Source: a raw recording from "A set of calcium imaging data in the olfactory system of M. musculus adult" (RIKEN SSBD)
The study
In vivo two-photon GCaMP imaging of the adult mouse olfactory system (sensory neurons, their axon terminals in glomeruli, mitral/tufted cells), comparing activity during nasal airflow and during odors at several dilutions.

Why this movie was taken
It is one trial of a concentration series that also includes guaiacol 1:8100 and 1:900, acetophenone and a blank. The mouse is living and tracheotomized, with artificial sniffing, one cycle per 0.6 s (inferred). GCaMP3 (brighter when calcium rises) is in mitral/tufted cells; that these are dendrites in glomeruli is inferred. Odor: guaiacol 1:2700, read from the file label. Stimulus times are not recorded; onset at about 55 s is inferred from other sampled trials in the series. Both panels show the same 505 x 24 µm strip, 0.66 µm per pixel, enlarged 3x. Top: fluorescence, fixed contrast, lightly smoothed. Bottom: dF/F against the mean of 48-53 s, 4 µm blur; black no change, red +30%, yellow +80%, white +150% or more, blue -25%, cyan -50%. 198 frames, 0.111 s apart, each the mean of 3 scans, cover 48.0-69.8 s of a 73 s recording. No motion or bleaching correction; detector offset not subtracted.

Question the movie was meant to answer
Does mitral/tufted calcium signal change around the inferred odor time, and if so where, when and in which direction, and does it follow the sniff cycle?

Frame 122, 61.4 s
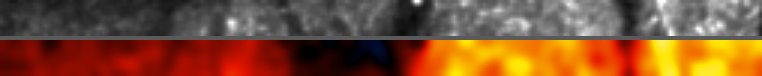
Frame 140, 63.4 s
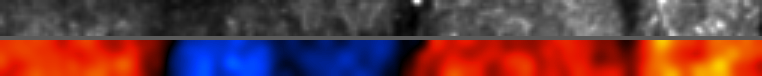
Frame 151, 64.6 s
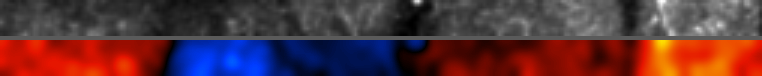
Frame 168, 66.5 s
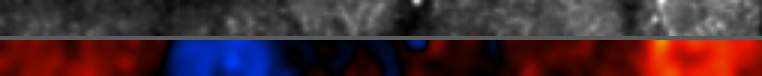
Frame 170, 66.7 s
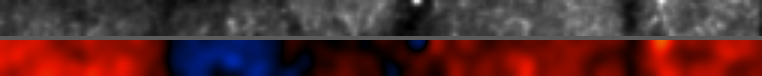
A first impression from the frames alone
Near-silent glomerular region responds mainly when odor apparently ends. Seen: this patch stays near or slightly below baseline through most of the odor period, then rises to about 37% between 61.4 and 62.3 s and fades over 5-7 s. As it rises, fine bright puncta become visible that were indistinct before, with one hot spot near its inner edge persisting to about 68.5 s. The excitation is sniff-modulated. Because resting fluorescence is low and detector offset is not subtracted, dF/F here is underestimated, so the off response could rival the on responses elsewhere. Established: some juxtaglomerular neurons fire at odor offset. Whether an off response in output dendrites is intrinsic rebound, release from inhibition, or late sensory input is a guess.

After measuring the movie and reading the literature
One smell unit brightens when the odor ends
In one mouse, a dim patch of presumed smell-circuit output dendrites stayed flat or slightly low for most of the time guaiacol was apparently on, then brightened strongly within about one sniff of its apparent end in 3 of 3 guaiacol trials, but not in 1 blank trial and only weakly and slowly in 1 trial with another odor.

The tests that would settle this cannot be run here: valve times are unrecorded, only one apparent odor duration of about 6 s exists, and receptor axons were not imaged.

What is seen: in one strip of one mouse, a dim patch, inferred in the record to be mitral/tufted dendrites in a glomerulus, brightens at the apparent end of guaiacol in 3 of 3 trials: 45, 37 and 37% at 1:900, 1:2700 and 1:8100. All 64 of 64 sub-blocks rise in each, against 0 of 64 in the blank. Before odor the patch is not silent; it follows each artificial sniff by about 3.6%. In early guaiacol that rhythm shrinks to 1.4%. The rise is within 0.11 s of the star patch's collapse. Puncta appear because faint existing structures brighten. Frame averaging and the excerpt cannot create a step lasting seconds, in the opposite direction to its neighbours.

An OFF response is therefore the likeliest reading. A fixed delay from onset, 5.5-6.0 s across trials, is not excluded, and a small ramp precedes offset without following concentration.

Mechanism is inference. Simple rebound is weakened because acetophenone abolishes the same patch's rhythm, and suppresses the star patch by over 20%, with no comparable overshoot. That is one trial, with some drift and a slow rise of up to 8.8%. I favour, at about even odds, inhibition in odor followed by release onto guaiacol-related drive. The early dip does not show inhibition, because the blank dips similarly. The tail shared with the right patch does not show common drive, because the correlation vanishes on detrending. Residual guaiacol at the nose remains open.

A further lead: after guaiacol, the patch's sniff rhythm runs later than at baseline, by 46, 45 and 18 degrees, with no such shift in the blank or acetophenone. It fades, includes zero late at 1:8100, is not clearly graded, and similar lasting shifts occur in the middle and V patches.

The phenomenon is known. PMC13066794, opened in passages, reports distinct, anticorrelated ON and OFF responses in mitral/tufted glomerular dendrites and suggests release from inhibition. PMC3578271 shows OFF responses that follow odor duration in juxtaglomerular neurons. What is left is one patch across three dilutions, the acetophenone contrast, and the phase lead. The source paper could not be read, and its Fig 6 or S6 may already plot these traces. I score it as a real new case of a known kind.

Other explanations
Rivals 1 and 2 are alternatives or parts of the mechanism within the OFF reading; 3-6 deny it.

1. Pure rebound or simple release from inhibition (about 20%). For: rise at offset, rhythm reduced before it. Against: the acetophenone comparison. Inhibition hidden near the fluorescence floor could rescue it.

2. Residual low-concentration guaiacol exciting a high-affinity glomerulus suppressed at high concentration (about 30%; overlaps the favoured mechanism). For: long tail, slower decay at 1:900, sniff phase still shifted. Against: no ON response at 1:8100 and no earlier offset rise there.

3. Slow recruitment at a fixed delay of 5.5-6 s from onset (about 10%). For: one duration only, and a small ramp before offset. Against: step within 0.11 s of the star patch's fall, together with changes in star, V and middle patches. Needs a duration series.

4. Valve or airflow switching without odor (3%). The blank shows no rise (0 of 64 blocks), but does dip around 55-61 s, so some non-odor change at switching is possible.

5. Motion, focus, bleaching, averaging or display (2%). The 3-scan average and cycle smoothing blur about 0.1 s and 0.6 s and cannot make a seconds-long step; the 48-69.8 s excerpt omits the full return to baseline. Increase maps repeat (r 0.83-0.96).

6. Interneuron, receptor-axon or out-of-focus signal (under 10%). Identity rests on the record's inference.

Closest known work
Nearest: PMC13066794 (opened in passages). Two-photon imaging of mitral/tufted glomerular dendrites in awake Thy1-GCaMP6f mice: ON and OFF glomeruli largely distinct and anticorrelated, OFF glomeruli suppressed during odor, ON glomeruli after it, release of inhibition suggested. Same: OFF excitation beside post-odor suppression of an ON patch, lasting seconds. Differs: tracheotomized mouse with fixed sniffs, three dilutions, sniff phase resolved. That paper lists concentration scaling as untested. What is left as new is small: one patch with the OFF response at three dilutions, the acetophenone dissociation, and the sniff phase.

PMC3578271 (opened in passages): OFF responses in juxtaglomerular neurons whose latency follows odor duration; different cell type, and it has the duration test missing here.

PMC6397952 (opened in passages): mitral/tufted units selective for concentration increments or decrements; electrophysiology.

PMC11908152 (opened in passages): non-monotonic mitral/tufted glomeruli explained by inhibition; relevant to rival 2, no OFF responses in the passages read.

PMC8059884 (opened in passages): glutamate input to mitral/tufted dendrites can rise slowly and outlast odor.

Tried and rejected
- Motion or focus: small shifts in the main movie, fine structure conserved, maps repeat. Acetophenone is less clean: up to 1.4 px drift within the trial and 2.8 px from the main movie.
- Blank baseline brightness in the dim patch is about twice the others, so its gain or plane may differ; it still shows the sniff rhythm, so the test could detect activity.
- Early dip as proof of inhibition: rejected, the blank dips similarly.
- Shared source with right or star patch from tail correlation: rejected after detrending.
- Concentration order of the pre-offset ramp: not found.
- Phase shift unique to the OFF patch, or graded with concentration: not supported.
- Ranking against ON patches after offset subtraction: impossible, detector zero is not in the files.

